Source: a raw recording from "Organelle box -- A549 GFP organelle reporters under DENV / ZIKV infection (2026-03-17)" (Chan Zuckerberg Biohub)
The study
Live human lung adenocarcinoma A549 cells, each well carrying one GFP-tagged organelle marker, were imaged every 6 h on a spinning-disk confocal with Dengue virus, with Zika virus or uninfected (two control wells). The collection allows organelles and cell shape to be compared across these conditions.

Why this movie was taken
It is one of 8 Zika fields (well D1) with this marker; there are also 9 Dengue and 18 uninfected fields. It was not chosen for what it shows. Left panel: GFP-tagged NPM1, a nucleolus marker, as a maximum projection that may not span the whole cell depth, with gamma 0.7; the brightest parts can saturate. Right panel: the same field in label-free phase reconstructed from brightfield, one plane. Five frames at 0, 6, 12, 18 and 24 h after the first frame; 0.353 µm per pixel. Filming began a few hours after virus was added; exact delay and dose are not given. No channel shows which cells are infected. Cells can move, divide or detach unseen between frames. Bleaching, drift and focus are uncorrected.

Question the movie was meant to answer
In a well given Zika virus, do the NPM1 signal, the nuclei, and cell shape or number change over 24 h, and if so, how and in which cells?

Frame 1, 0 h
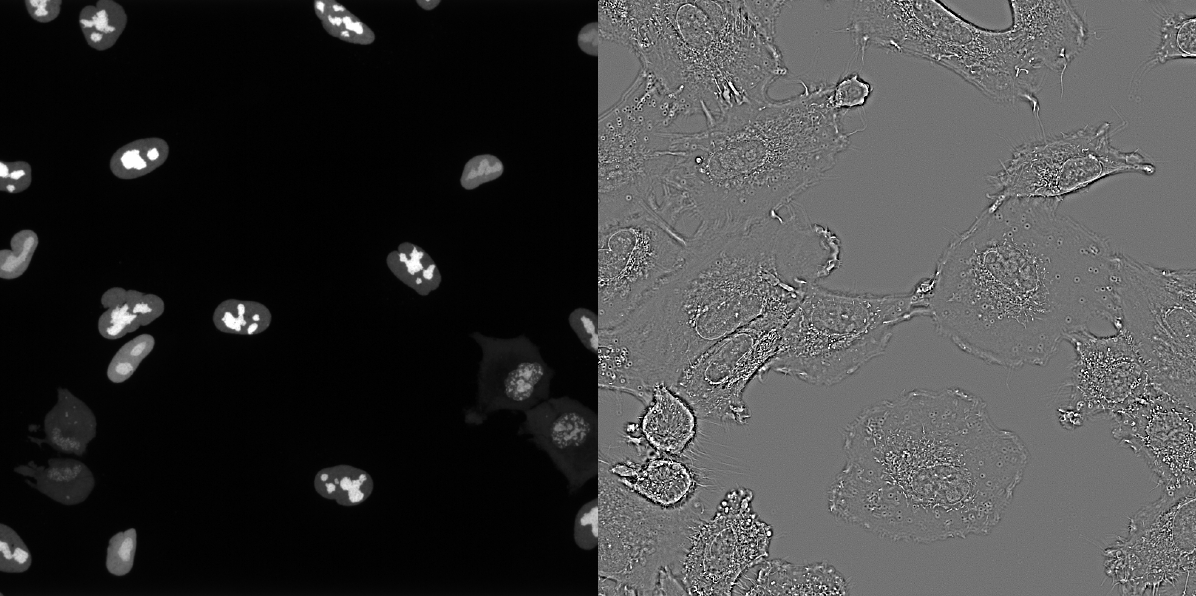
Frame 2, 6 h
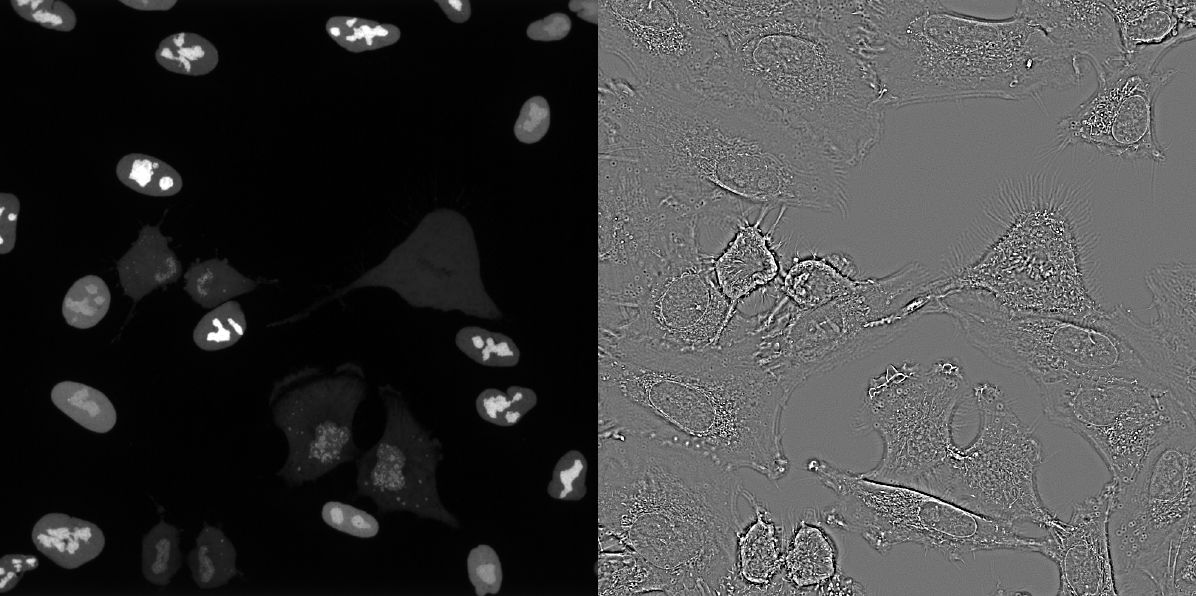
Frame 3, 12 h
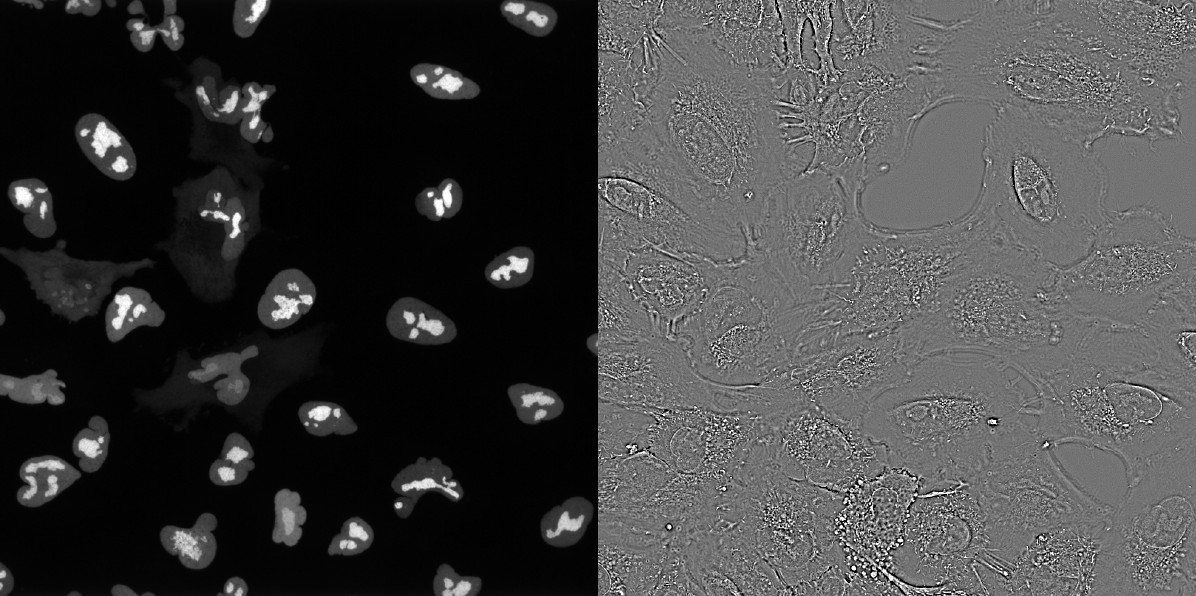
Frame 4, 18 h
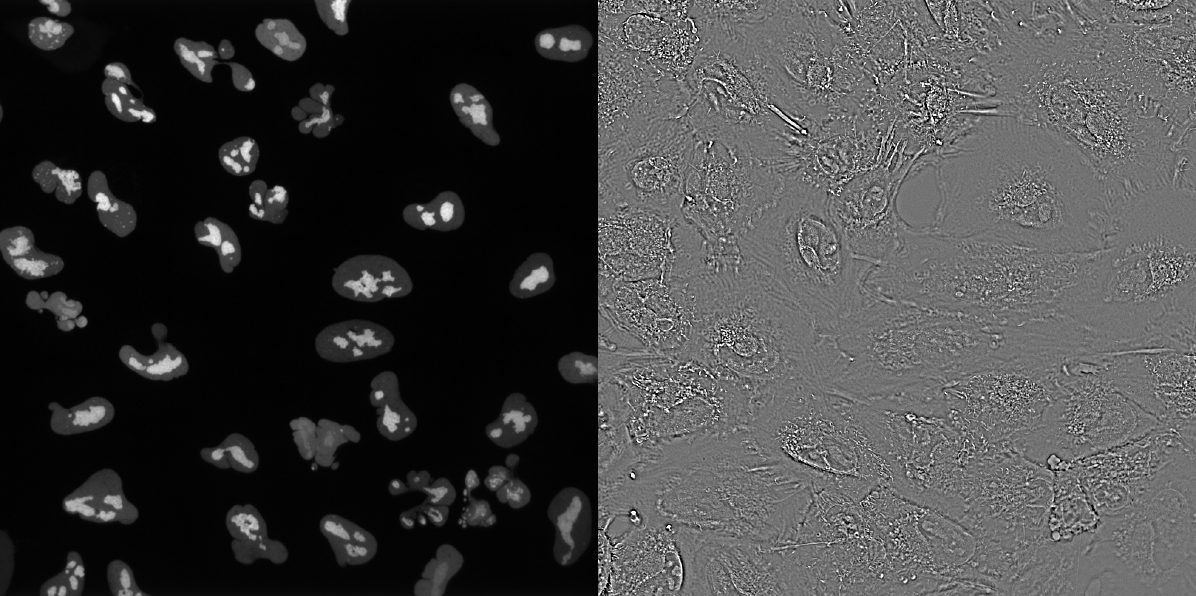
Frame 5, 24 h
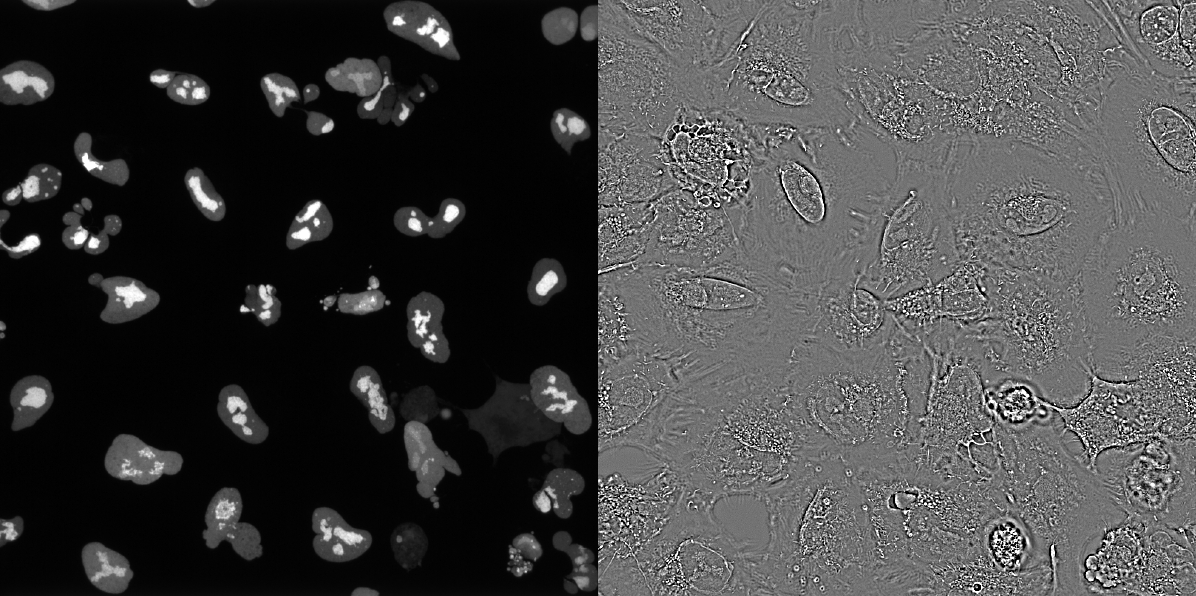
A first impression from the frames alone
Nuclei deform widely while their nucleoli stay compact. Seen: at 0-6 h most nuclei are smooth ovals with a few exceptions. By 12 h many are notched or scalloped, and by 18-24 h most are bent, budded or split into lobes, yet nearly all still hold dense NPM1 condensates. By the earlier comparison, strongly concave nuclei make up about half at 18-24 h in this well, against about a quarter in uninfected fields. Known: Zika gathers ER into a perinuclear compartment that can dent the nucleus. Inference: nuclear envelope shape fails before, and more widely than, nucleolar organisation, so the insult is mechanical or mitotic rather than general nucleolar stress.

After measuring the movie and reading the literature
More misshapen nuclei in the Zika well
After 24 h, 57 of 79 scored nuclei in three fields of one Zika well were bent, budded or lobed, against 17 of 42 in two uninfected fields, and their nucleoli mostly stayed bright; an already published distortion of nuclei by the virus's replication compartment may explain this, but no test here could show the virus was the cause.

No test here ties nuclear shape to virus: there is no infection marker, one Zika well and 6-h sampling. What is seen is a difference between fields. At 24 h, 57/79 scored nuclei in three Zika fields were bent, budded or lobed, against 17/42 in two uninfected fields and 12/23 in one Dengue field; at 0 h Zika and uninfected were alike, 12/37 and 9/23. All three Zika fields exceed both uninfected fields. In this movie, "most are deformed" holds (20/27), but strong lobing is a minority (6/27; 27/79 in all Zika fields, 4/42 uninfected).

Three things weaken this. Uninfected nuclei become irregular when crowded (25% sparse, 61% crowded; crowded Zika 68%). More touching objects were excluded from the uninfected fields; in the worst case the comparison narrows to 26/51 against 57/85, and severe shapes to 13/51 against 27/85. And scoring was only partly blind. Maximum projection can merge stacked nuclei or hide dents, though equally in all conditions.

Nucleoli mostly persist. NPM1 contrast does not differ between smooth and severe Zika nuclei, but bright nucleoli are close to saturation, so only large losses are excluded. Severe nuclei carry more small foci, so nucleoli are partly subdivided. This argues against wholesale nucleolar dispersal, not against all nucleolar stress. The first reader's order, envelope shape failing before nucleolar organisation, is not shown as failure of the envelope: NPM1 remains nuclear.

A mechanical cause is plausible but untested. A granular body fills the hollow of at least 4 of 11 deformed Zika nuclei picked by eye. Pocket texture beats random perinuclear spots in 17/21 Zika nuclei, but in 2/3 uninfected and 2/3 Dengue nuclei too, and it is not higher in severe ones. It therefore does not identify a viral structure.

The idea itself is in print. PMC8699624 reports a mature Zika compartment beside the nucleus by 24 h, with the nucleus typically distorted and Dengue slower; PMC13288479 shows the vesicle clustering in A549. What may be left is the live count in A549, the rosette forms and retained NPM1. A post-mitotic origin has slight support: 2 of 4 recently divided Zika nuclei at 12 h are lobed, two uninfected ones are smooth, yet one uninfected rosette appears at 24 h. The record reports none of this.

Deciding test: replicate wells at matched density, a chromatin marker filmed every 10 minutes, then dsRNA or NS3 staining of the same cells.

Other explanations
1. Crowding, ordinary A549 irregularity or a well difference unrelated to virus (about 25%). For: uninfected >=1 is 25% in sparse (n=24) and 61% in crowded (n=18) surroundings; crowded Zika is 68% (n=25), hardly different. Uneven exclusion of touching pairs. One Zika well. Against: sparse Zika is 74% (n=54) and severe shapes are 30-44% vs 4-17% at either density.

2. Faulty nuclear reassembly after mitosis, perhaps around the compartment (about 15% alone). For: at 12 h, 2 of 4 measured Zika nuclei with residual cytosolic GFP are lobed (solidity 0.77, 0.77; the others 0.92, 0.90), while the two uninfected ones at 12 h are 0.96 and 0.97. Zika causes mitotic defects in neural progenitors (PMC5180086). Against: very few cells; one such rosette occurs in an uninfected field at 24 h (U2_7, solidity 0.68); two early Zika_6 nuclei are also 0.87-0.89; PMC8699624 saw normal-looking division. Not testable at 6-h spacing.

3. Apoptosis or general cytopathy (about 7%). For: rounded, blebbed cells at 24 h. Against: deformed nuclei mostly lie in spread cells with high NPM1 contrast; no death marker.

4. Projection or processing artefact (about 3% for the group difference). The maximum projection can merge overlapping nuclei into false lobes, hide dents facing up or down, and cut links between lobes outside its depth. It is equal across conditions, but more stacking in crowded or dying cells could add some lobes. Saturation (up to 0.62% of field pixels) limits the nucleolar comparison.

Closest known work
Nearest: PMC8699624 (opened, passages). Same: Zika and DENV-2 compartments beside the nucleus, mature in 79% of infected Zika cells at 24 h, nucleus "typically distorted" (the returned passage was cut off after "distorted into"), DENV slower. Differs: SNB19 cells, fixed staining, no NPM1 in the passages read. Left as new: counts in live A549, rosette forms, and NPM1 retained in the lobes.
PMC13288479 (opened, passages): Zika vesicles cluster at the MTOC in A549, within vimentin and microtubule cages; no match for nuclear deformation words.
PMC13517270 (opened, passages): toroidal Zika compartment beside the nucleus; NS3 sufficient for a similar structure; no match for nuclear-shape words.
PMC10754076 (opened, passages): perinuclear ER clusters in live Zika infection; no nuclear shape result in the passages read.
PMC10766649 (opened, passages): SUN2 supports flavivirus replication, including in A549; no nuclear deformation in the passages read.
PMC5180086 (opened, passages): Zika mitotic defects and micronuclei in neural progenitors.
PMC12968617 (abstract only): vimentin cage in DENV and ZIKV infection.
PMC7354628 (abstract only): nucleoporin cleavage in DENV and ZIKV infection.

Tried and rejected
Raw solidity with touching nuclei left in: inflates control deformation. NPM1 contrast as a correlate of shape: no difference, near the saturation ceiling. Pocket texture as a Zika-specific sign: controls too few and not different. Cytosolic-GFP halo as a mark of recent division: few true cases, several hits are mitotic cytoplasm or neighbours. A sandbox folder, other10, that I had not opened was not used. Crops were shuffled but I had already viewed the fields, so scoring was only partly blind. One scorer, no repeat scoring.

